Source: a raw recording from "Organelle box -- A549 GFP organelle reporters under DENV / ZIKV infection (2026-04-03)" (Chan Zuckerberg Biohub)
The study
Live A549 human lung adenocarcinoma cells, each well carrying one GFP-tagged organelle marker, were imaged in 3D on a spinning-disk confocal every 6 h in two uninfected replicate wells, a dengue-virus well and a Zika-virus well. The collection allows organelles and cell shape to be compared across these conditions.

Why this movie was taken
It is one field of an uninfected control well (A1), one of 18 uninfected fields with this marker; no virus was added. Left: GFP-tagged LAMP1, a lysosome marker, in grey. Right: the same field in label-free phase, reconstructed from brightfield, one plane. 0.352 µm per pixel. Only 4 frames, at 0, 6, 12 and 18 h after the first frame; filming began a few hours after virus was added to the infected wells. GFP is a maximum projection that may not span the whole cell depth, so depth is lost and the two panels need not show the same level. GFP is reduced in size and shown at gamma 0.7 with fixed contrast; the brightest parts can saturate. Bleaching, drift and focus are uncorrected. Cells can move, divide or detach unseen between frames. The virtual-stain nucleus and membrane channels are not shown.

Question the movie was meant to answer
Without virus, how do the LAMP1-GFP signal and the cells' shape, number and position compare across 18 h, as a baseline for the infected wells?

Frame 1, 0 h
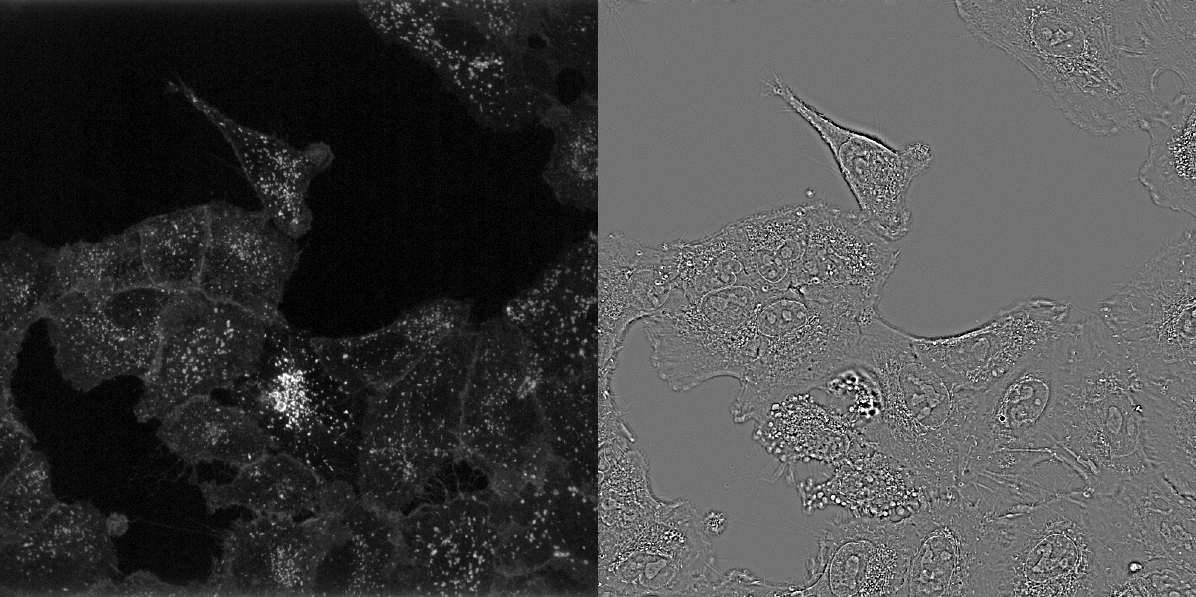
These are A549 cells, an epithelial lung cancer line that grows as flat, adherent islands. LAMP1 is a heavily glycosylated protein of the late endosome and lysosome membrane, so the tag marks the compartments where cells digest endocytosed and autophagic cargo. Motors carry lysosomes along microtubules, inward toward the nucleus or outward to the periphery, and this placement is known to respond to nutrients and stress. The uninfected well asks how much lysosomes and cell shape vary over 18 h without virus.

At the start, the cells form spread sheets with open ground between them, and their intact nuclei with nucleoli suggest mostly healthy interphase cells. Most hold dozens of separate LAMP1 puncta, often denser near the nucleus. Fainter LAMP1 outlines cell borders, probably tagged protein at the plasma membrane, thickened where neighbours abut. Above the main sheet, one cell is elongated, with a long thin process and blunt lobes poor in lysosomes, a shape that suggests migration, though one frame cannot show it.

One cell carries a far brighter, crowded cluster including a ring-like, swollen compartment, beside coarse vacuoles in phase; high expression, lysosomal stress or engulfed debris could explain it. Two nearby cells are packed with granules but have dim LAMP1, so much of that material is probably not lysosomal, perhaps lipid droplets.

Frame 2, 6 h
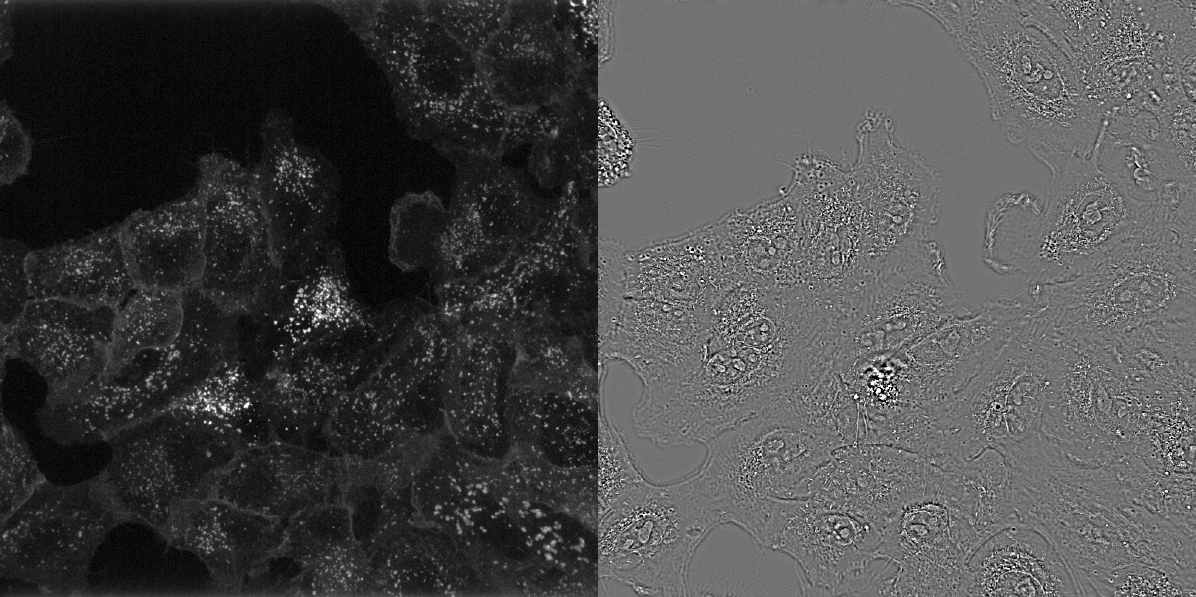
Over six hours the uninfected cells rearrange and spread into open ground: the island and its upper-right neighbours now meet across part of the former gap, and the left-hand clearing is bridged by cells and survives as smaller pieces. The elongated cell, whose lower lobe already touched the island, may have joined it as the lobed edge cell near its old position. One cell facing the gap extends a broad protrusion with almost no puncta and a ruffled rim, where LAMP1 signal is stronger than in the thin sheet behind, probably because folded plasma membrane adds up. This resembles a lamellipodium, where actin polymerization typically pushes the membrane outward and excludes organelles, while its lysosomes stay near the nucleus.

Two intensely LAMP1-positive clusters, about 49 µm apart and similar in brightness, replace the single one. Division of the bright cell could pass its lysosomes to two daughters, but a second bright cell could have moved in. The coarse vacuoles stay within about 10 µm of their old place, apart from both clusters, so the earlier link between them looks doubtful. Where the two granule-packed cells stood, flat cells with similarly dim, fine LAMP1 puncta now extend into the clearing. They are probably the same cells, spread thin so that their granules no longer crowd, although replacement by neighbours is possible. Elsewhere lysosomes remain separate, largely perinuclear puncta, so this remodelling needs no virus.

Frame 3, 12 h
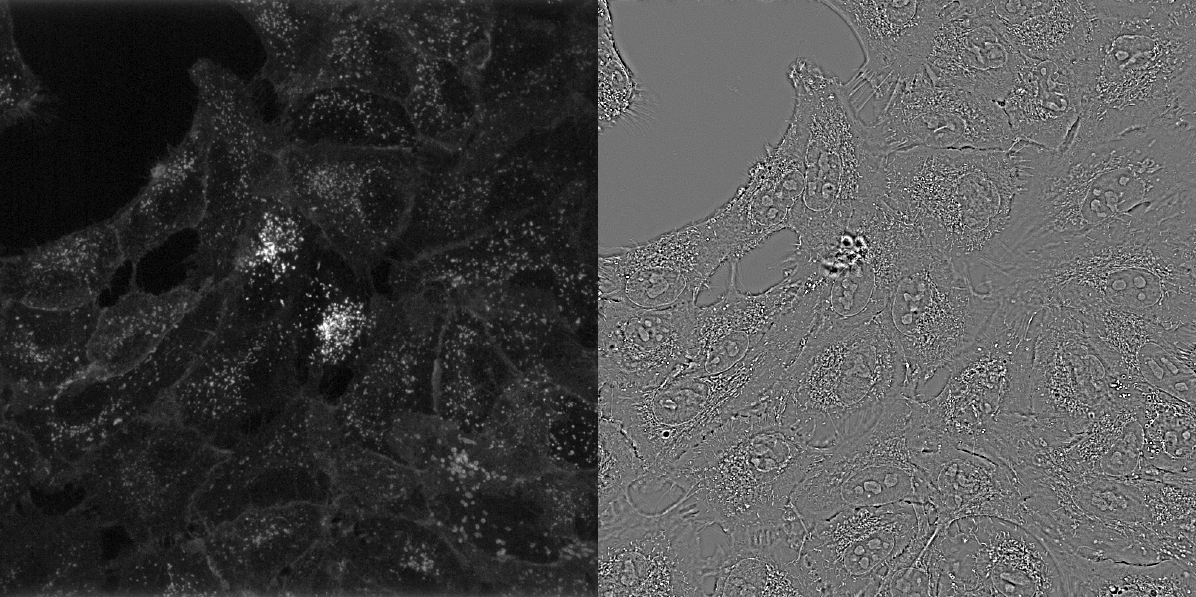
The uninfected sheet keeps closing its open ground. Cells from the island and its upper-right neighbours now meet across most of the gap that separated them, and the lower clearings have shrunk to slits or small holes. Migration and spreading probably do most of this, though unseen divisions may contribute. One edge cell reaches into the remaining clearing with a narrow tip, and fine spikes, either filopodia or retraction fibres, line the cell front opposite. Just behind the margin, an oval hole of roughly 350 µm² crossed by a thin strand has opened where cells met with at most a slit between them, so neighbours can also pull apart.

The two intensely LAMP1-positive clusters now lie closer together, about 36 µm apart, and remain packed beside nuclei. Their similar brightness fits sister cells, but no division was seen. The coarse vacuoles have moved to the edge of the upper cluster, whose puncta overlap their near side in the projection. Most of the vacuolated body still matches only a faint LAMP1 haze, as at 6 h, so it may be a dying-cell remnant rather than swollen lysosomes. Most other cells still hold separate puncta, so crowding alone has not visibly reorganised their lysosomes.

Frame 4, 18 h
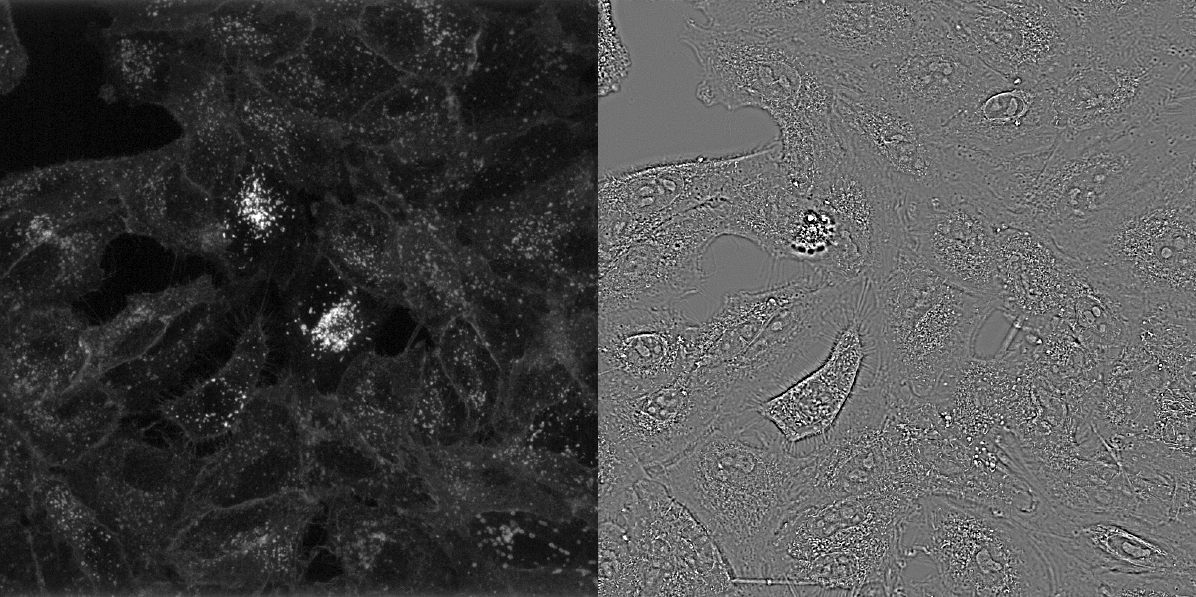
The uninfected sheet is still advancing: a lobed cell, either from the upper group or the one that probed with a narrow tip at 12 h, spreads into the large clearing, while the lower margin moves up by as much as 25 µm behind a smooth, taut edge, perhaps held by an actin cable. Closure is uneven, because the hole behind that margin has roughly doubled in area as its neighbours pulled apart. Near the hole, one cell now has a compact, angular body with sharp phase borders, and fine LAMP1-outlined spikes radiate from it. These are probably retraction fibres left where a contracting cell stayed attached, either before mitosis or under stress. Its LAMP1 puncta surround a dark, rounded area, probably the nucleus, but no chromosomes are visible to decide.

Both intensely LAMP1-positive clusters persist but lie farther apart, about 50 µm, so their approach by 12 h was not lasting; the upper one moved while the lower one stayed nearly in place. The vacuolated body, now rounder, shifts in the same direction as the upper cluster yet overlaps almost none of its puncta and matches only the faint LAMP1 haze, which further favours a remnant, possibly engulfed, over swollen lysosomes.

Across 18 h, most cells keep discrete puncta. The virus-free baseline therefore already includes migration, contraction and large cell-to-cell LAMP1 differences.

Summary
Lysosomes serve A549 cells as digestive compartments, and motors can move them along microtubules between nucleus and periphery while actin and adhesions reshape the cell. At 0 h, uninfected cells formed islands around wide open ground, most holding discrete LAMP1 puncta, often denser near the nucleus, with fainter LAMP1 along cell borders. By 6 h the islands met across part of the gap, one edge cell spread a ruffled protrusion nearly free of lysosomes, and two granule-packed cells had probably flattened into a clearing. By 12 h most of the gap had closed, yet a hole opened behind the margin. At 18 h the sheet had advanced further, the hole had roughly doubled, and a compact cell stood among fine LAMP1-outlined spikes. One intensely LAMP1-positive cluster at 0 h was replaced by two at 6 h, which persisted to 18 h. Migration and spreading probably drove closure; division may have contributed but was not seen. Most cells kept separate puncta despite crowding.

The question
The movie answers partly. All four frames show discrete, often perinuclear LAMP1 puncta in most cells, with no field-wide clustering or loss; detected puncta per 1,000 µm² of cell area fall only from about 85 to 75, and they also decline in two other uninfected fields, where bleaching or focus could contribute. Cell-to-cell brightness differs greatly throughout. Shape changes from open islands to a nearly continuous sheet, with open ground falling from roughly 41% to 23%, 12% and 8%, still with protruding and compact cells. Recognisable nuclei rise from about 23 at 0 h to about 35 at 18 h by approximate hand count, but division and immigration cannot be separated. Cells move in different directions, and from 12 to 18 h the lower bright cluster stays almost still while the upper moves about 15 µm, so whole-field drift cannot explain most of this motion, though small drift is not excluded. Saturation, bleaching and projection limit intensity comparison, and one field cannot represent 18.

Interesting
First, one intensely LAMP1-positive cluster became two of similar brightness between 0 and 6 h. Another field of this well also shows one such cell at 6 h and two near its place at 12 h. Sister cells inheriting lysosomes and high tag expression is plausible, with moderate confidence; a second cell could have entered. Imaging every 10 minutes with a nuclear marker would decide, and total LAMP1 staining plus a cathepsin activity probe would separate overexpression from lysosome expansion.

Second, a coarse vacuolated body persisted for 18 h, lying near the upper cluster at 12 and 18 h, with mostly faint LAMP1. It may be a dying-cell remnant carried on or inside a neighbour; confidence is low to moderate. 3D membrane staining, a pH-sensitive dye and annexin V could show whether it is engulfed and acidified.

Third, a few cells toward the lower right held conspicuously larger, sparser LAMP1 puncta, clearest at 6 and 12 h and still present at 18 h. Lysosome fusion, swelling or impaired reformation could explain this; the size difference is fairly clear, its cause is not. Acidity and cargo-degradation probes, with electron microscopy, would test function.

